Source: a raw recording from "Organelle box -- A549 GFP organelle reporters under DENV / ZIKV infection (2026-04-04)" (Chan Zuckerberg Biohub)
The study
Live A549 human lung adenocarcinoma cells, each well carrying one GFP-tagged organelle marker, were imaged in 3D every 6 h on an Andor Dragonfly spinning-disk confocal: uninfected, or infected with Dengue or Zika virus. For this marker there are two wells and 18 fields per condition; fields of one well may overlap and are not independent replicates.

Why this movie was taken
It is one field of the Zika condition (well B3) in a systematic collection, not chosen for what it shows, and may be uneventful. Left: GFP-tagged GOLGA2, a Golgi marker, as a maximum projection that may not span the whole cell depth, shown with gamma 0.7; the brightest parts can saturate. Right: label-free phase of the same field, one plane, reconstructed from brightfield. Scale 0.352 µm per pixel. Five frames, at 0, 6, 12, 18 and 24 h after the first; filming began a few hours after virus was added, dose not given. No channel reports which cells are infected. Cells can move, divide or detach unseen between frames. No correction for bleaching, drift or focus was added.

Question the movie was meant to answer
Do the Golgi marker's distribution and brightness, and the cells' appearance, change over 24 h in a Zika-exposed well, and how does this compare with uninfected and Dengue wells?

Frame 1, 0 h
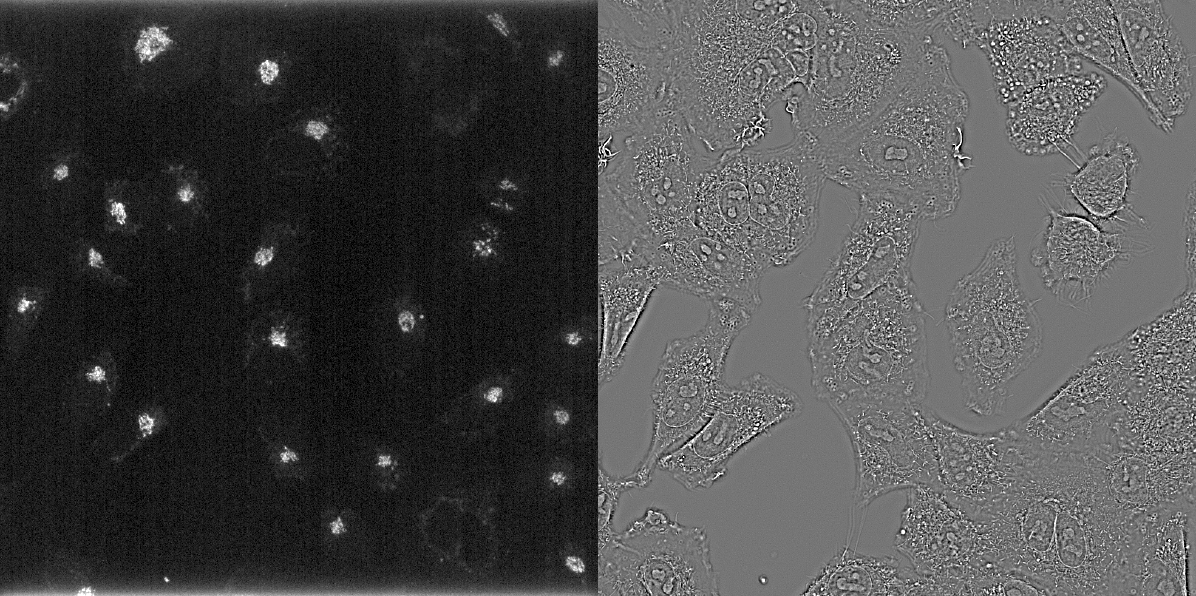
These A549 lung epithelial cells carry GFP-tagged GOLGA2 (GM130), a matrix protein on the cis-Golgi, where cargo arrives from the ER. GOLGA2 helps tether incoming vesicles and link stacks into a ribbon, which dynein normally gathers along microtubules near the centrosome. Zika replicates on ER membranes, and its new particles pass through the Golgi, where furin cleaves prM. The experiment asks whether exposure to virus disturbs this organelle over a day.

For now, the Golgi is mostly intact: in most cells GOLGA2 forms one compact, textured cluster, some with faint strands reaching outward. Exceptions already exist. Two neighbouring, contracted cells trailing retraction fibres hold GOLGA2 as scattered spots in one and two short bars in the other; they are probably recent daughters rebuilding a Golgi dispersed in mitosis. A few cells carry it as a dim, open ring, probably around the nucleus, and two adjacent cells packed with large granules or vacuoles have only weak, diffuse signal, which could reflect low expression, stress or infection.

The phase view shows mainly spread, attached cells with clear nucleoli, in patches separated by open substrate. Because filming began hours after virus addition, this is not a pre-infection baseline, and nothing identifies infected cells.

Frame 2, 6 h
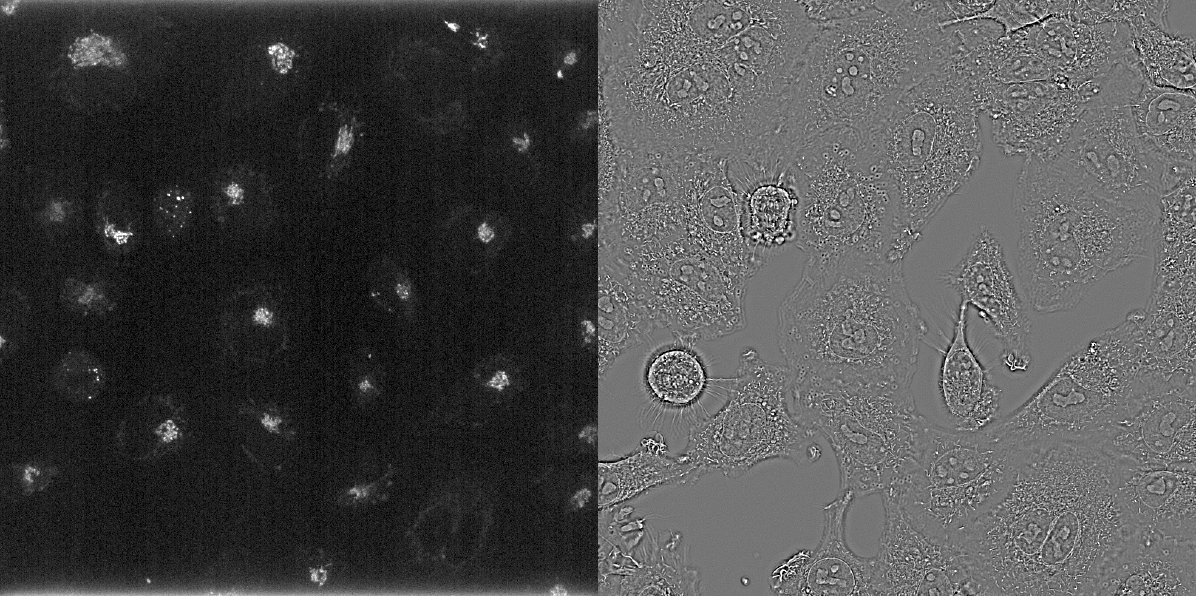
Cell division now explains the clearest GOLGA2 changes. Two cells have rounded up, and both have lost their compact Golgi, leaving a few bright spots in faint haze. The smooth, spherical one, anchored by retraction fibres, is very probably mitotic: in other cells, CDK1 phosphorylates GOLGA2, blocks vesicle tethering and helps break the ribbon into pieces that daughters can inherit. The other, with a rough, blebby margin, could be mitotic or dying.

The isolated elongated cell has apparently divided unseen. Two smaller, tapered cells joined by a thin process now occupy its place, each with a small cluster and stray spots. The earlier contracted pair has probably spread into cells with single compact Golgi, supporting the daughter-cell reading.

The formerly granule-packed neighbours look flatter and less granular, still with weak GOLGA2, favouring low expression over worsening stress. Most other cells keep a clustered Golgi, so no Zika-specific disruption is evident.

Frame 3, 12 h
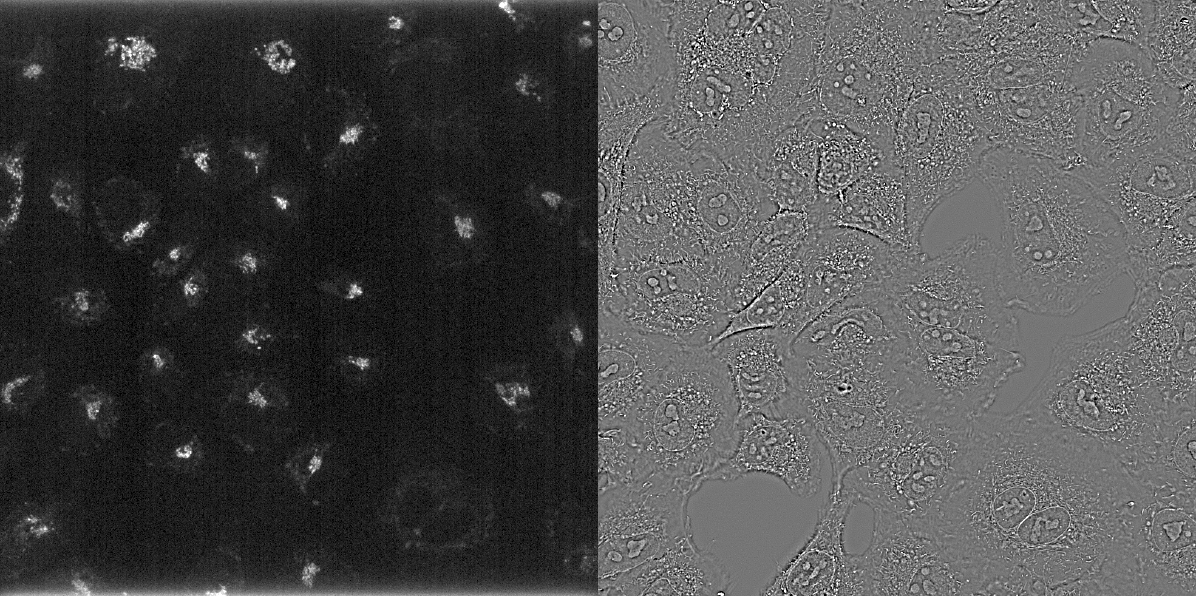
The two cells that had rounded up have very probably completed mitosis and rebuilt their Golgi. Both round forms are gone, and small, closely placed cells with compact GOLGA2 clusters now occupy that area. This favours division over death for the rough-edged cell too, although movement during the six-hour gap makes exact parentage uncertain. In other cells, GOLGA2 dephosphorylation after mitosis restores vesicle tethering, and dynein gathers the fragments near the centrosome.

The two tapered cells have apparently spread side by side, each with its own compact Golgi. Division, spreading and movement are together narrowing the open substrate.

The faint GOLGA2 ring, present since 0 h, surrounds two adjoining nuclei in one large cell. It probably reflects a thinly distributed Golgi in a binucleate cell, perhaps after failed cytokinesis, rather than new viral fragmentation. A cell at the field edge has a long, curved Golgi, but its history is unseen. Most other clusters persist, so no spreading Golgi disruption or cell loss is evident.

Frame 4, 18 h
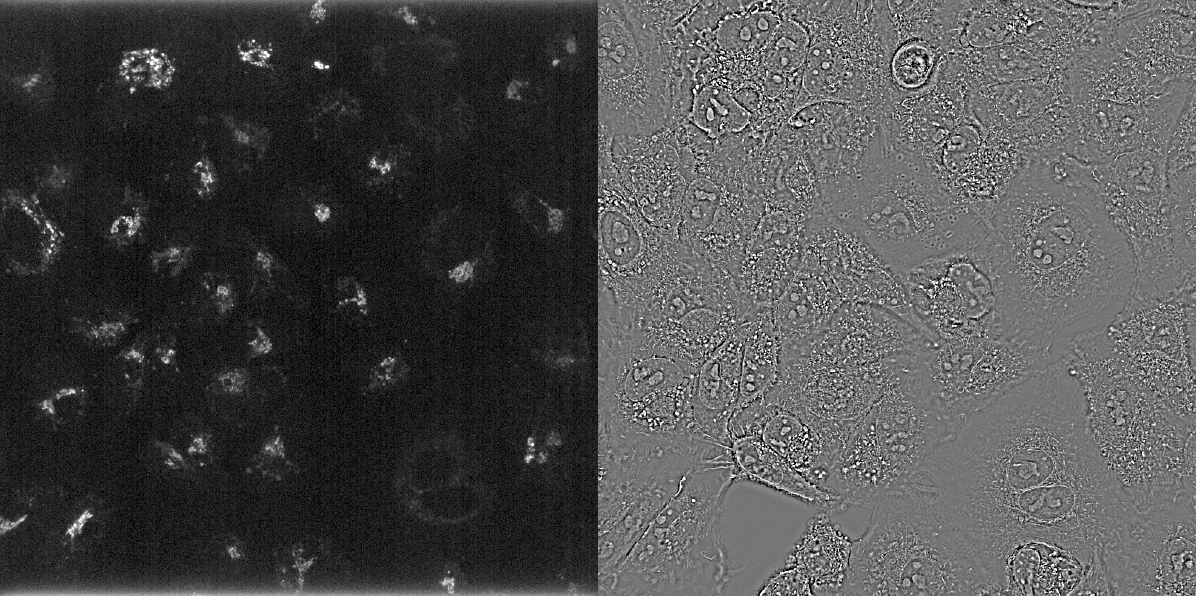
Golgi ribbons are now opening in many cells. GOLGA2 forms looser, patchier clusters with gaps, but stays near the nucleus instead of dispersing through the cell. The typical Golgi fills about two thirds of its outline, against more than four fifths at 12 h, while total GOLGA2 signal has not fallen, so the layout has changed without a loss of marker. Two uninfected fields keep compact Golgi at this time, so cell cycle and crowding alone are unlikely to explain it.

The clearest case is a large, apparently multinucleate cell near the top: its Golgi, still broad and bright, has become coarse lumps around gaps, and its margin has turned rough. More of the edge cell is in view, showing beaded GOLGA2 curving around its large nucleus, while the binucleate cell keeps its faint ring.

A newly rounded cell near the top retains a small, bright GOLGA2 bar. Unlike the earlier rounded cells with scattered spots, it does not look like a mid-mitotic cell; it could be entering or leaving division, or detaching. Several other cells have contracted and look rough and granular, one trailing retraction fibres, yet keep Golgi clusters. They could be recent daughters or stressed cells.

Meanwhile, neighbours have spread or moved into most of the open substrate, so there is no sign of widespread cell loss.

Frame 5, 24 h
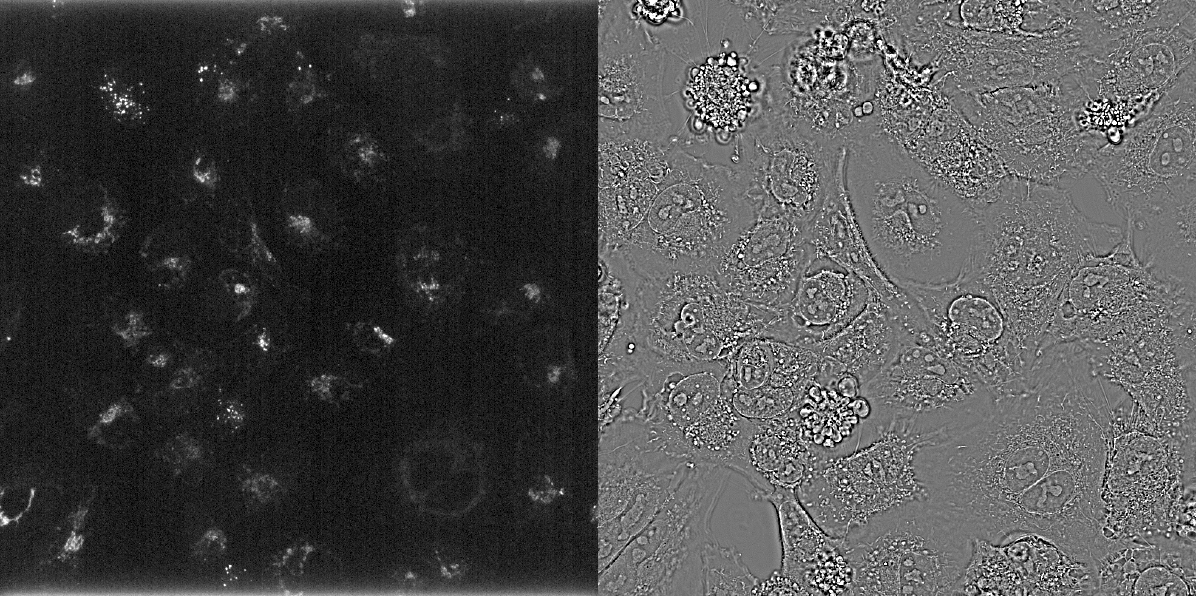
Cell death now becomes the main change. At least five cells have collapsed into rough clusters of blebs and granules, some shedding small bodies, which strongly suggests apoptosis; the mitotic cell seen earlier was a smooth sphere. In several of them GOLGA2 has broken into separate bright puncta. The clearest is near the top, where the large cell with a coarse, lumpy Golgi stood at 18 h. It is probably the same cell, though the six-hour gap hides the transition. In other cells, caspases cleave golgins (PMC4635215), dismantling the Golgi, so this final fragmentation is probably a consequence of dying.

Total GOLGA2 signal in the field has also dropped, by roughly 40% since 18 h. The binucleate cell's faint ring has not dimmed and no such drop occurs in two uninfected fields, so uniform bleaching is unlikely; loss of marker in dying or stressed cells would fit.

Attached neighbours mostly keep Golgi near the nucleus, as compact clusters, looser dim patches or a crescent around it. The collapse is therefore confined to individual cells.

Some cells that looked rough at 18 h may have been early casualties. Neither uninfected field shows such blebbed collapse, which makes virus exposure a plausible cause. Elsewhere, epidemic Zika strains killed A549 cells only from about 48 h, while an African strain showed early apoptosis in about 10% of infected cells by 24 h (PMC6912272). Strain, dose and which cells are infected are unknown here, so the cause remains open.

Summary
GOLGA2 helps tether vesicles at the cis-Golgi and link its stacks into a ribbon, which dynein gathers near the nucleus. Zika assembles on ER membranes and sends new particles through this organelle.

At 0 h most cells held one compact Golgi. Two contracted, probably post-mitotic cells held it as spots or short bars. At 6 h, two rounded cells had scattered GOLGA2; by 12 h they had gone, and small cells with compact Golgi occupied that area, which fits mitotic disassembly and rebuilding. Cells also spread into open substrate through 18 h.

At 18 h many Golgi became looser and patchier but stayed near the nucleus, without loss of total signal, while some cells contracted and roughened. At 24 h at least five cells had collapsed into blebbed clusters, probably apoptotic, GOLGA2 formed separate puncta in several, and total GOLGA2 signal fell. Most attached neighbours kept a perinuclear Golgi. The system therefore shows reversible dispersal, probably mitotic, early on, then looser ribbons and fragmentation in individual dying cells.

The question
GOLGA2 distribution does change: reversibly around probable divisions (6 to 12 h), then towards looser Golgi. The typical Golgi fills about 0.85 of its outline at 12 h and about two thirds at 18 and 24 h. Cell appearance changes most at 24 h, when blebbed cells appear. The typical Golgi also dims, but Golgi in uninfected fields dim by up to about a third over the day, so early dimming is weak evidence. The roughly 40% fall in total signal from 18 to 24 h is stronger: neither uninfected field shows it, and the binucleate cell's ring did not dim.

Compared with one field from each of two uninfected wells, loosening and blebbed collapse stand out: those fields kept Golgi filling above 0.8 of their outlines, with dividing cells but no comparable blebbed clusters. One field from the second Zika well loosened and showed blebbed cells too. One field from each of two Dengue wells also loosened, somewhat less, with blebbed cells, so neither change is specific to Zika; the late fall in total signal was smaller in the second Zika field and absent or slight in Dengue. With six fields and infected cells unmarked, this supports an effect of virus exposure without proving it; counting all 18 fields per condition, by well, would test it.

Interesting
1. The binucleate cell keeps a faint GOLGA2 ring around both nuclei in all five frames. Two nuclei may share one Golgi spread along several microtubule-organising sites, or the cell may simply express little marker: large cells with similar dim rings occur in an uninfected field, so the ring is unlikely to be viral. The persistence is clear, the cause a guess. Staining centrosomes, microtubules and endogenous GOLGA2 would test it.

2. The large Golgi near the top, in an apparently multinucleate cell, is broad at 6 h, coarser at 12 and 18 h, and probably becomes the puncta of a dying cell at 24 h, with its GOLGA2 signal down by about two thirds. Ribbon loosening might precede death by hours. I have low to moderate confidence, since identity across the gaps is inferred. Imaging every ten minutes with a caspase reporter and a viral-protein stain at the end would order these events.

3. At 18 and 24 h some contracted cells show a sharply outlined, rounded nuclear region, and at 24 h one has a bright GOLGA2 bar beside it. Nucleoli inside suggest it is the nucleus itself, perhaps pushed up by contraction. In infected A549 cells, Zika replication vesicles gather on one side of the nucleus at the microtubule-organising centre by 24 h after infection (PMC13288479), where the Golgi normally sits, so crowding there could also loosen the ribbon. Confidence is low; staining dsRNA, DNA and membranes in 3D would distinguish these.

